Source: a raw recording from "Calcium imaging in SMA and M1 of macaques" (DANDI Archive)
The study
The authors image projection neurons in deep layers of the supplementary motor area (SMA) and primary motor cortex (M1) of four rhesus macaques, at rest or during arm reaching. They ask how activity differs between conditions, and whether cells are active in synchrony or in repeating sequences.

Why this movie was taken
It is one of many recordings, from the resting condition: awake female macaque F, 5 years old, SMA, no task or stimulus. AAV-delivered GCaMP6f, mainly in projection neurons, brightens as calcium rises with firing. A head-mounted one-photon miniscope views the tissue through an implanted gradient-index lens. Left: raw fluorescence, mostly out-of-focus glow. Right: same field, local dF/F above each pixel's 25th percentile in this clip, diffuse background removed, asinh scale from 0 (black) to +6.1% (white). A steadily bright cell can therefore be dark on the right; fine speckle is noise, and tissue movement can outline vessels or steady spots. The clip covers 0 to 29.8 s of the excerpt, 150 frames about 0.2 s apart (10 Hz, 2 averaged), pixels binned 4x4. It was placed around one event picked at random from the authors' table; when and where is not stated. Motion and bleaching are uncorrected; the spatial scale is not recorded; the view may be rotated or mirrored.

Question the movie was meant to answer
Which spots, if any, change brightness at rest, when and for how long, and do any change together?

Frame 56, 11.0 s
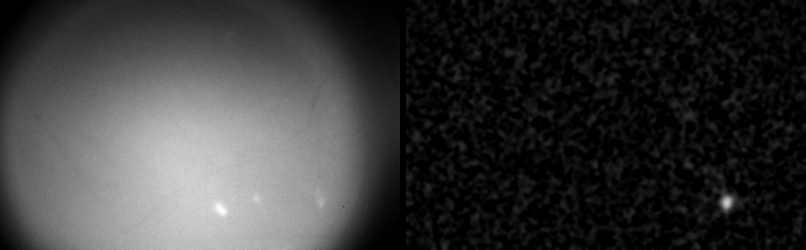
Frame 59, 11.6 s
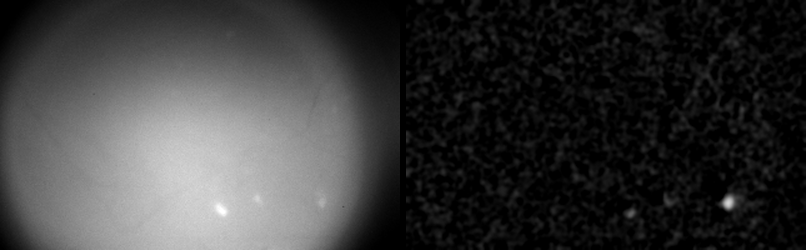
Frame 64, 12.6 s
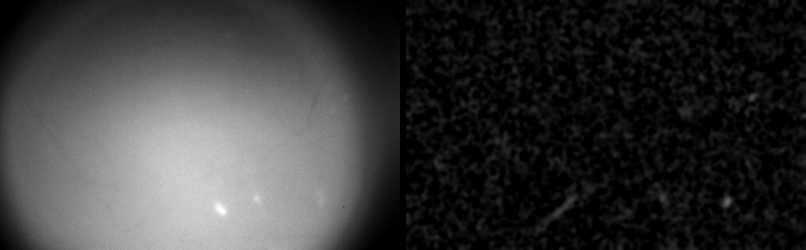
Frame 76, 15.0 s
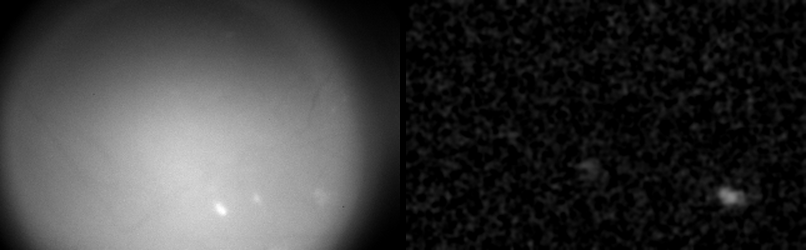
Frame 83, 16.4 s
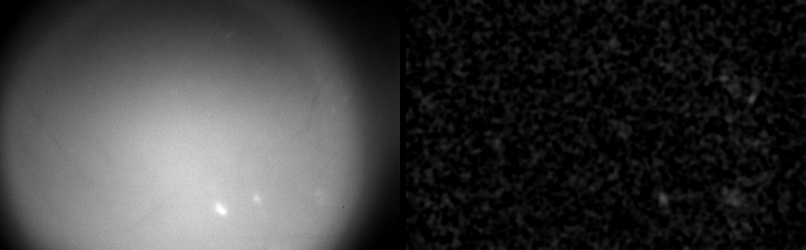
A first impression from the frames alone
Both tissue-movement episodes begin about 0.8-1 s after the sixth neuron starts a burst. Seen: the sixth neuron's GCaMP6f rise starts near 10.8 s and the steady cells shift from 11.6 s. It starts again at 17.2 s and the steady cells shift from 18.0-18.2 s. No other clear displacement was noted. Counterexample: its third burst (28.4 s) has no obvious shift by 29.8 s, so the count is two of three. Established: SMA neurons can discharge before self-initiated movement, and body or orofacial movement shifts the brain. Inference: the cell may be active before small unmonitored movements of the resting animal. Chance is a serious alternative with two events, and out-of-plane motion could alter this soma's brightness.

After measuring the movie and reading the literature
Cell bursts before two brain jolts, probably chance
In a resting monkey, one brain cell lit up just under a second before each of two small tissue jolts in a 30-second clip, but one of its three bursts had no jolt, and in another recording of what is probably the same spot no such burst came before either of two jolts, so chance is the likeliest explanation.

The test that would settle this cannot be run here: displacement triggered on this cell's bursts over the full recording, with video. The test that could be run in another clip came out against a fixed lead.

What is seen: one neuron near the lens edge brightens at 10.8 and 17.2 s, and the tissue shifts at 11.6 and 18.0-18.2 s. Registration of the raw panel, validated with an injected shift, finds these as the clip's only fast displacements, against noise of 0.04-0.07 px. A third burst at 28.2 s is followed by no jolt up to the clip's end at 29.8 s, apart from a 0.2 px return of slow drift. So 2 of 2 jolts are preceded and 2 of 3 bursts followed.

The rises are not movement. They begin before any shift, the soma stays in place while brightening, and a tracked ROI agrees with a fixed one. Two-frame averaging limits lag precision to about 0.2 s; the dF/F display is not involved, because the rises are in the raw panel. Excerpting leaves only two jolts to count.

Could it be chance? Shifting the jolts gives this cell both hits in 3% of shifts for a 0.5-1.5 s window, 0.8% for a narrow fitted window and nearly 10% for 0-3 s. The narrow figures speak against chance, but cell, lag and window were picked after looking.

Rec_16120151 is very probably the same field: four regions match at similar offsets. Around the predicted soma no sampled position rose more than 2.6 units before either jolt, against 27 and 35 units here. A soma near that place was active at the clip's start, so activity could be seen there. Identity remains inferred: the adjacent pair is oriented differently, and focus may differ. In rec_16120153 no detected cell preceded both jolts, and cell matching was not possible.

Jolts occur in three of three clips of monkey F, two each, and in none of three clips of other monkeys. Five of six share a direction pattern; the second jolt here is small and differs, which leaves room for different movements. That they are movements of the animal is inference. They are non-uniform across the field, so rigid correction may leave residual motion; this was not tested on the authors' traces.

The paper mentions spontaneous movements, live video and rigid correction, and aligns calcium to task events only in the passages read. PMC8211867, opened, reports activity before cued reaches in macaque motor cortex.

My reading: a true order in one cell and one clip, most likely chance (about 75%); a lead over some movements, or a shared cause, remains possible.

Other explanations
1. The cell fires before some small movements, not all of which jolt the tissue: about 15%. For: SMA site, two matching lags, the second main jolt differs from the others (below). Against: third burst, no burst at the matched spot in rec_16120151; no behaviour record. 2. Cell and jolt share a cause, such as arousal or a movement already under way: about 8%; not separable from 1 without video. 3. The rises are out-of-plane motion: about 1%. The rises start 0.8 s before lateral shift, the bright steady cell's fitted amplitude stays 0.97-1.02 in the windows tabulated, the third rise has no jolt, the tracked trace is nearly unchanged. Pure z-motion was not measured otherwise. 4. File or display artefact: about 1%. Frame differences show no splice or repeat; the rises are in the raw panel, so the 25th-percentile dF/F did not make them. Averaging two raw frames blurs lags by up to 0.2 s but cannot make a 0.8 s lead. Excerpting matters: the clip was placed around a random calcium event, possibly one of this cell's, and holds only two jolts.

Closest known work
Nearest opened: PMC12192352 (opened at passages), the same data; SMA cells modulated around cued targets and reaches. Left as new, if real: a lead over spontaneous tissue jolts at rest, in one cell. PMC8211867 (opened at passages): two-photon imaging of macaque motor cortex; tissue motion is something to stabilise, and offline decoding leaves chance about 100 ms before reach onset. Same: activity before movement. Differs: cued reaches, many dendrites, measured kinematics. PMC8802326 (opened at passages): fidgets drive spontaneous neural and haemodynamic signals; no single-cell lead over brain motion in the passages read. PMC12103638 (opened at a passage): SMA single-unit activity in prepared movement sequences. PMC5661357 (abstract only): human fMRI, SMA activity several seconds before self-initiated hand movement.

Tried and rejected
Motion as the source of the rises: rejected. A hidden jolt after the third burst: only a 0.2 px y drift-back. Neighbour cell (318,193) also scores before both jolts; it lies about 10 px away, so bleed-through is possible, and its larger rises at 14.6, 19.2 and 23.4 s have no jolt. In the other monkey F clips some cells precede one jolt of two: (195,233), (92,284), (198,194) in rec_16120153 and (211,249) in rec_16120151, as y,x; none precedes both. Matching rec_16120153: patches give inconsistent offsets (+15,-10 for steady cells; 0,-1 interior), so the rim probably drives the fit and no cell identity is claimed. Similar jolts throughout: 5 of 6 share rightward shift with upward shift in the upper field; the second main jolt does not clearly (upper-left 0.10, 0.04 px). My first draft called them all similar; that is corrected. Literature searches for SMA preactivation and brain-motion papers gave few direct matches.

